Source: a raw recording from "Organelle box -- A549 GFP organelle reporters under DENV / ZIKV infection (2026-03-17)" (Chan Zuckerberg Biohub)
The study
Live A549 human lung adenocarcinoma cells, each well carrying one GFP-tagged organelle marker, were imaged in 3D every 6 h on a spinning-disk confocal, in two uninfected control wells, a Dengue-virus well and a Zika-virus well.

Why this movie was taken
It is one of 9 fields filmed with this marker in the Zika well (D5), part of a systematic collection allowing markers and infection conditions to be compared; it was not chosen for what it shows. Left: GFP-tagged G3BP1, a marker for stress granules, as a maximum projection that may not span the cells' whole depth (gamma 0.7; the brightest parts can saturate). Right: label-free phase, one plane, reconstructed from brightfield. Five frames at 0, 6, 12, 18 and 24 h after the first; 0.353 µm per pixel. Filming began a few hours after virus was added; exact delay and dose are not given. No channel reports which cells are infected. Cells can move, divide or detach unseen between frames. Bleaching, drift and focus are uncorrected. Fields of one well may overlap and are not independent replicates.

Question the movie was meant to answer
Does the distribution or brightness of G3BP1, or the number and appearance of the cells, change over 24 h in a Zika-virus-exposed well, and if so when and in which cells?

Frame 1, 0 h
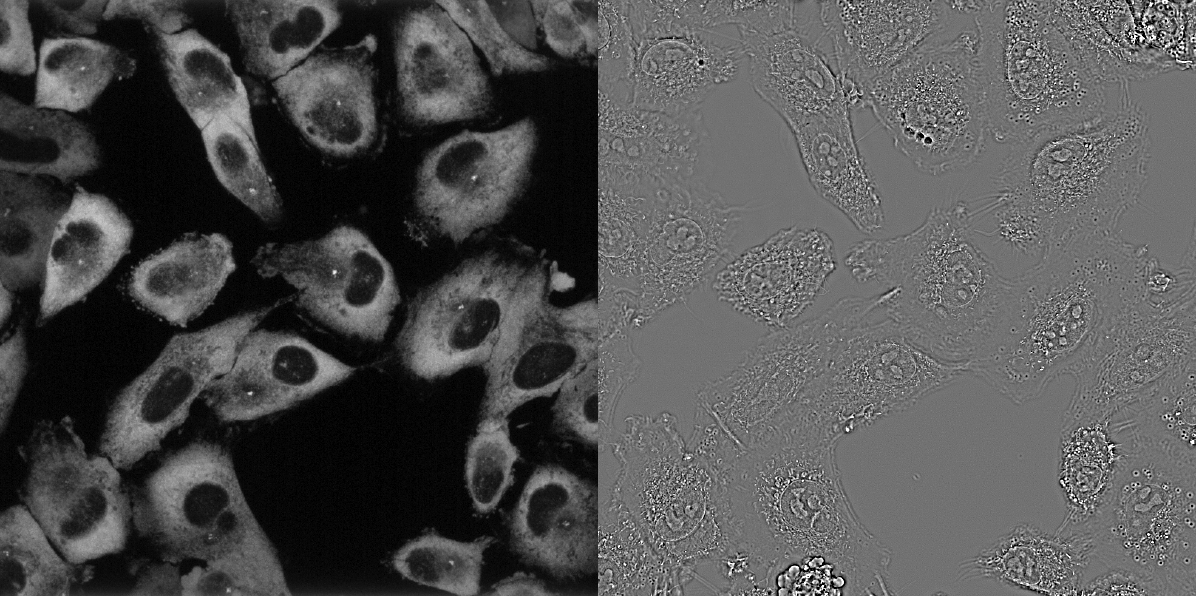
These A549 lung epithelial cells hold almost all their G3BP1 dissolved in the cytoplasm, so they are not mounting an overt stress-granule response. G3BP1 is an RNA-binding protein. When stress kinases such as PKR phosphorylate eIF2α and translation initiation stalls, ribosomes run off mRNAs, and G3BP1 crosslinks the exposed RNA into many cytoplasmic condensates. Zika replicates on remodelled ER and makes double-stranded RNA that can activate PKR, yet in other studies its capsid and RNA interact with G3BP1 and infected cells assemble fewer granules (reviewed in PMC6613768). The experiment therefore asks whether exposed cells form granules, suppress them or eventually die.

Here G3BP1 fills the cytoplasm smoothly and is largely excluded from the nuclei, apart from faint intranuclear specks. About half the cells carry one compact focus, often beside the nucleus. One focus per cell is unlike the scattered granules of classical stress, and uninfected cells of this line carry it too; it may mark a centrosomal site or a small aggregate, but no second marker identifies it. Several nuclei are already bean-shaped or lobed, as in the uninfected wells, so that shape belongs to these cells' baseline.

Most cells are spread and attached, with visible nucleoli and open space between them. One rounded, heavily blebbed cell at the field's edge is probably dying, but one such cell cannot be attributed to Zika. Which cells are infected is unknown.

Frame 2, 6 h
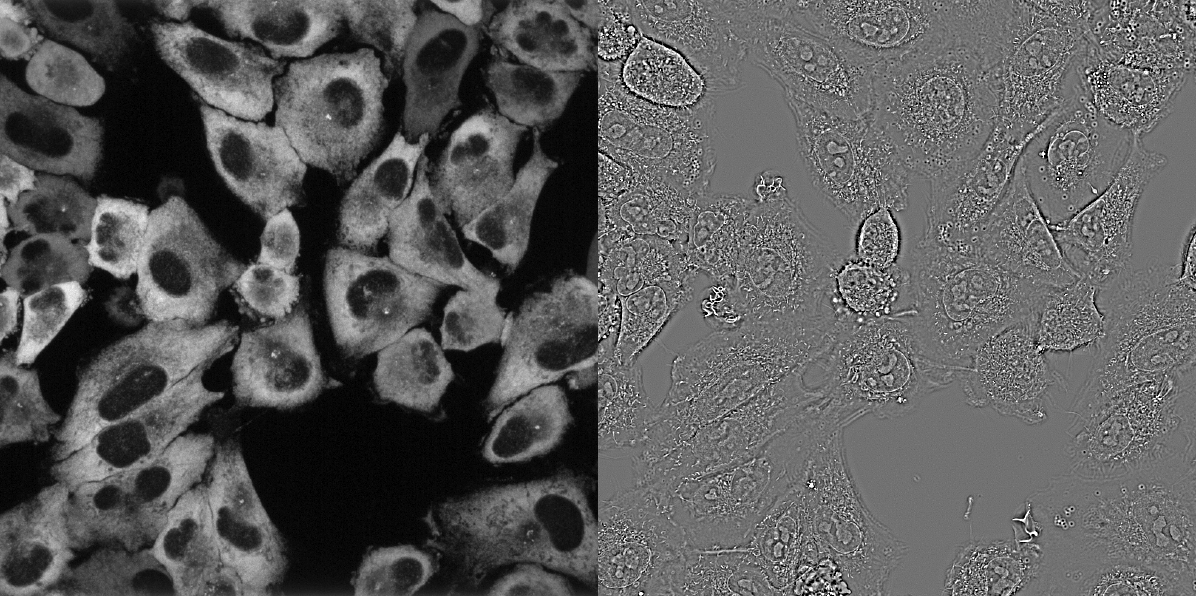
The cells keep G3BP1 dissolved in the cytoplasm, so through 6 h they show no broad translation arrest of the kind that assembles stress granules. The smooth signal and mostly dark nuclei persist, and several cells still carry only one or two compact foci near the nucleus. These lone foci have not multiplied into scattered granules, which weakens the idea that they were early stress granules. The absence of granules cannot separate uninfected cells from cells in which Zika blocks assembly.

The population has become more crowded, with more and often smaller cells closing parts of the gaps. Division and migration probably both contribute, though neither was caught between frames. Two small, rounded cells touching in the centre could be daughters respreading, but the knobbly surface of one also fits detachment or early death. A smooth, rounded cell lacking a clear nuclear shadow may be in mitosis. Small, weakly fluorescent clumps in the gaps are probably cell remnants; widespread death is not evident.

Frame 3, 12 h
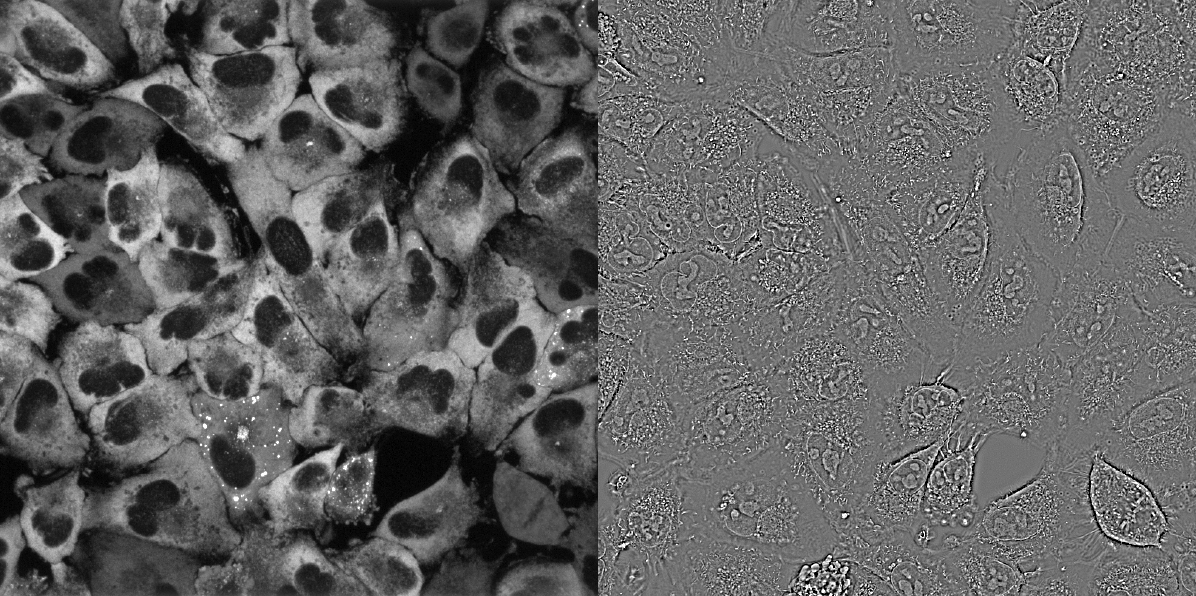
A few cells have now switched to a stress-granule-like state, while most keep G3BP1 dissolved. A spread cell below the centre, its smaller, beaded neighbour and cells at the right margin and upper right corner carry many scattered cytoplasmic condensates. In the spread cell, which also has a tight cluster beside its nucleus, the remaining diffuse G3BP1 is dimmer than in most neighbours, as expected if condensates draw on it, though expression also varies. Stalled translation, perhaps through PKR sensing viral RNA, is plausible; neither infection nor eIF2α phosphorylation is shown. Because an occasional cell also fills with granules in an uninfected well, so few responders cannot yet be attributed to Zika.

Many nuclei are indented or lobed around a juxtanuclear zone poor in G3BP1. Zika's remodelled ER can press a nucleus into a bean shape (shown in astrocytoma cells, PMC8699624), but lobed nuclei were present from the start and are just as common in uninfected wells, so they do not identify infected cells. Nor do they separate responders: the spread granule-bearing cell has a smooth oval nucleus, while the one at the right margin has several nuclear lobes.

The cells have closed most gaps, reducing open space from about 28% to 8% of the field. Division is contributing: one rounded cell has filled with diffuse G3BP1 around a thin bar that excludes it, probably a metaphase plate. It carries no granules. Widespread loss has not begun.

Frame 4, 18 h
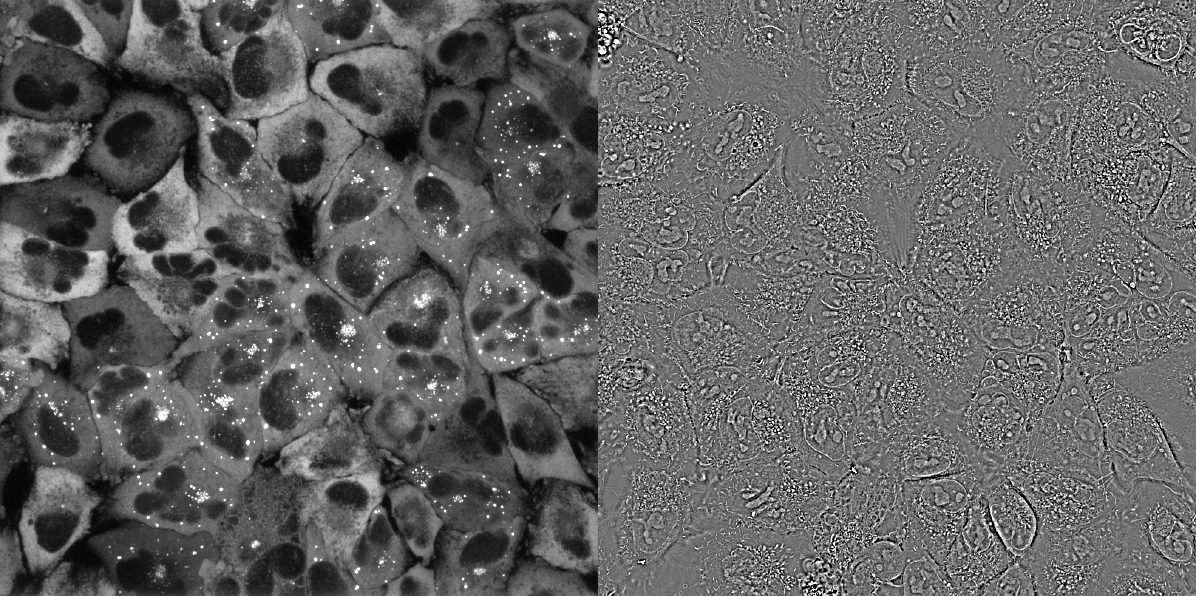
Granule assembly has spread from a few cells to a large minority, roughly four in ten, suggesting that many have now crossed a threshold for an RNA stress response. The responders form a nearly continuous patch from the lower left through the centre to the upper right. Many hold rounded G3BP1 condensates about 1 µm across in the outer cytoplasm plus a tight cluster of finer ones beside the nucleus, where remodelled membranes or transport along microtubules might concentrate them. This surge is absent from uninfected fields, where granule-filled cells remain rare. In other A549 work, Zika raises PKR-dependent eIF2α phosphorylation after 12 h of infection, yet no general arrest of translation was detected (PMC10653888), so granules here need not mean that all translation has stopped.

Diffuse G3BP1 does not sort the cells: the brightest and the dimmest are both mostly granule-free, so starting expression masks any depletion. Nuclei in granule-bearing cells are less sharply cleared of G3BP1, with nuclear signal near a quarter of the cytosolic level, against about an eighth in diffuse cells. G3BP1 may be entering these nuclei, although cytoplasm projected over the nucleus could give the same result.

Several granule-bearing cells have deeply lobed nuclei, and equally lobed cells at the upper left keep G3BP1 dissolved, so nuclear shape does not predict the response. The patch could reflect local viral spread or signals between neighbours; neither is shown.

One lower cell has a foamy cytoplasm, possibly vacuolating, but the layer remains nearly confluent, so this stress response precedes any broad cell loss.

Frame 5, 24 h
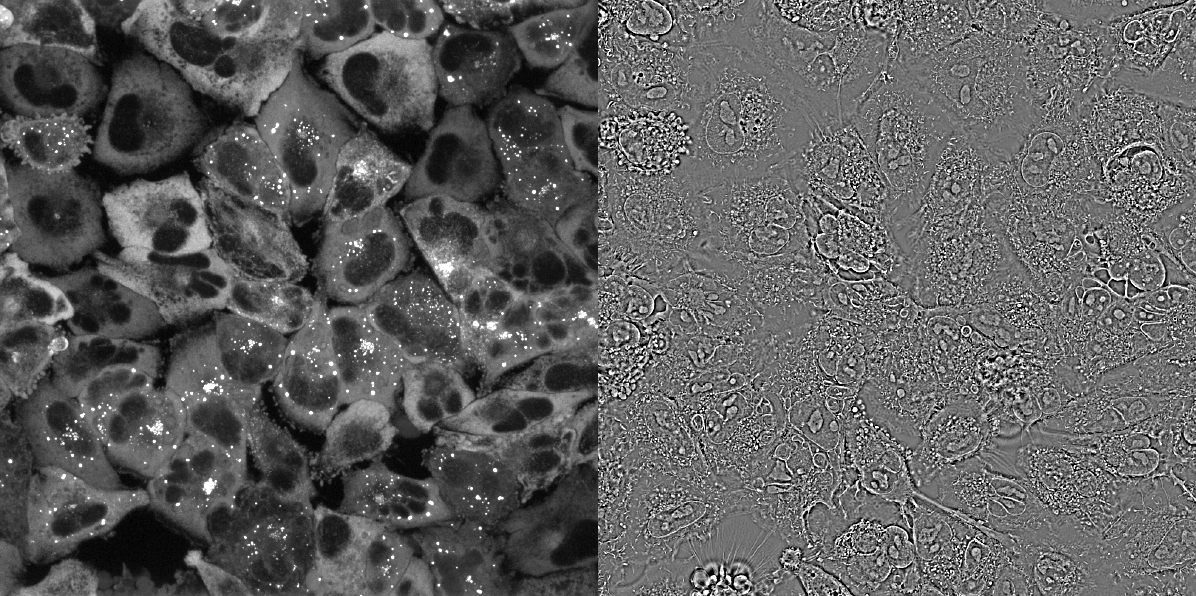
The granule response has persisted and recruited more cells, while part of the layer has begun to pull apart. In the lower-left patch, apparently the same cells keep their outer condensates and juxtanuclear clusters, so this looks like sustained stress rather than a brief pulse, although cycling within 6 h would be missed. An upper-central, an upper-right and a lower-left cell that seem to have held G3BP1 dissolved at 18 h now carry granules. The upper-central and lower-left ones have lost about a third of their diffuse signal, against about a tenth in two bright neighbours that stayed diffuse, which fits G3BP1 moving into condensates. Several upper-left cells, some with deeply indented nuclei, still have no granules, so nuclear shape and granule assembly remain separable.

Small gaps have reopened as cells retract, leaving beaded tags at some margins. One granule-bearing cell at the left is rounded and blebbed; a cell in that place at 18 h was still diffuse. At the right, cells have developed large clear vacuoles, including one with few or no granules, so vacuolation and granule assembly can also occur apart. Both are expected if late infection is injuring cells, yet many granule-rich cells stay spread, so granules alone do not mark imminent death.

Uninfected fields keep closing their gaps over this interval and form almost no granules, even when nearly confluent, so crowding alone is an unlikely cause. Zika is the likely one, but no label shows which cells are infected.

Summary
G3BP1 is an RNA-binding protein that stays dissolved while mRNAs are being translated and condenses when untranslated or fragmented RNA accumulates. At 0 and 6 h cells kept it diffuse in the cytoplasm, with at most lone foci, while the population became more crowded. By 12 h the layer had nearly closed, one cell was in apparent metaphase, and a few cells held many condensates. By 18 h a large minority, about four in ten, carried condensates, often scattered ones plus a cluster beside the nucleus. At 24 h the response persisted in the lower-left patch and had appeared elsewhere, as small gaps reopened and some cells rounded, blebbed or vacuolated.

The sequence fits infected cells sensing double-stranded viral RNA through PKR or RNase L and later suffering injury, with cells crossing the threshold at different times. In other A549 work, Zika raises PKR-dependent eIF2α phosphorylation after 12 h without detectable general translation arrest (PMC10653888). Infection, PKR activity and translation were not measured here, and G3BP1 condensation alone does not establish classical stress granules.

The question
Yes: G3BP1's distribution changes, from diffuse at 0 and 6 h to granular in a few cells at 12 h, a large minority at 18 h and more cells at 24 h. Three fields from the two uninfected wells stay diffuse apart from a rare granule-filled cell, although one also becomes nearly confluent. A second Zika field follows the same course; a Dengue field shows fewer granules. Diffuse brightness does not separate responders from other cells at 18 h, but two cells that seem to gain granules by 24 h dim more than two bright granule-free neighbours. Cell density rises to near confluence by 12–18 h; small gaps and injured cells appear at 24 h, without wholesale loss, whereas uninfected layers are still filling. Responders include cells with smooth and with lobed nuclei. Lobed nuclei are equally common in uninfected wells and therefore do not report infection.

The movie answers what changes and when, to within 6 h, but only partly in which cells. Comparison with uninfected wells makes Zika the likely cause, but there is only one Zika well and no label for infected cells.

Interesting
1. The condensates may be of two kinds: small, round, scattered ones and tight juxtanuclear clusters. In other A549 studies, RNase L activation produces small, round G3BP1 bodies distinct from stress granules (PMC7008361). Confidence that the patterns differ is moderate; identity is unknown. Test with PKR or RNase L knockouts, hybridisation to intact mRNAs, and emetine, which blocks stress granules but not RNase L bodies; poly(A) staining alone would not separate them.

2. Nuclei of granule-bearing cells exclude G3BP1 less sharply: at 18 h the nuclear signal is about 0.24 of the cytosolic level in 12 such cells and 0.13 in 13 diffuse ones. Weaker nuclear barriers or nuclear import of RNA-binding proteins could explain it, as could cytoplasm projected over the nucleus. Confidence is moderate in the difference, low in its cause. Test with single optical sections, a nuclear-envelope marker and a freely diffusing fluorescent protein.

3. Granule-bearing cells form a patch at 18 h, suggesting local viral spread or neighbour signalling; shared local history is also possible. Confidence is low from one field. Test with a Zika reporter, frequent imaging, spatial statistics, and entry-blocking antibody or interferon-receptor blockade.

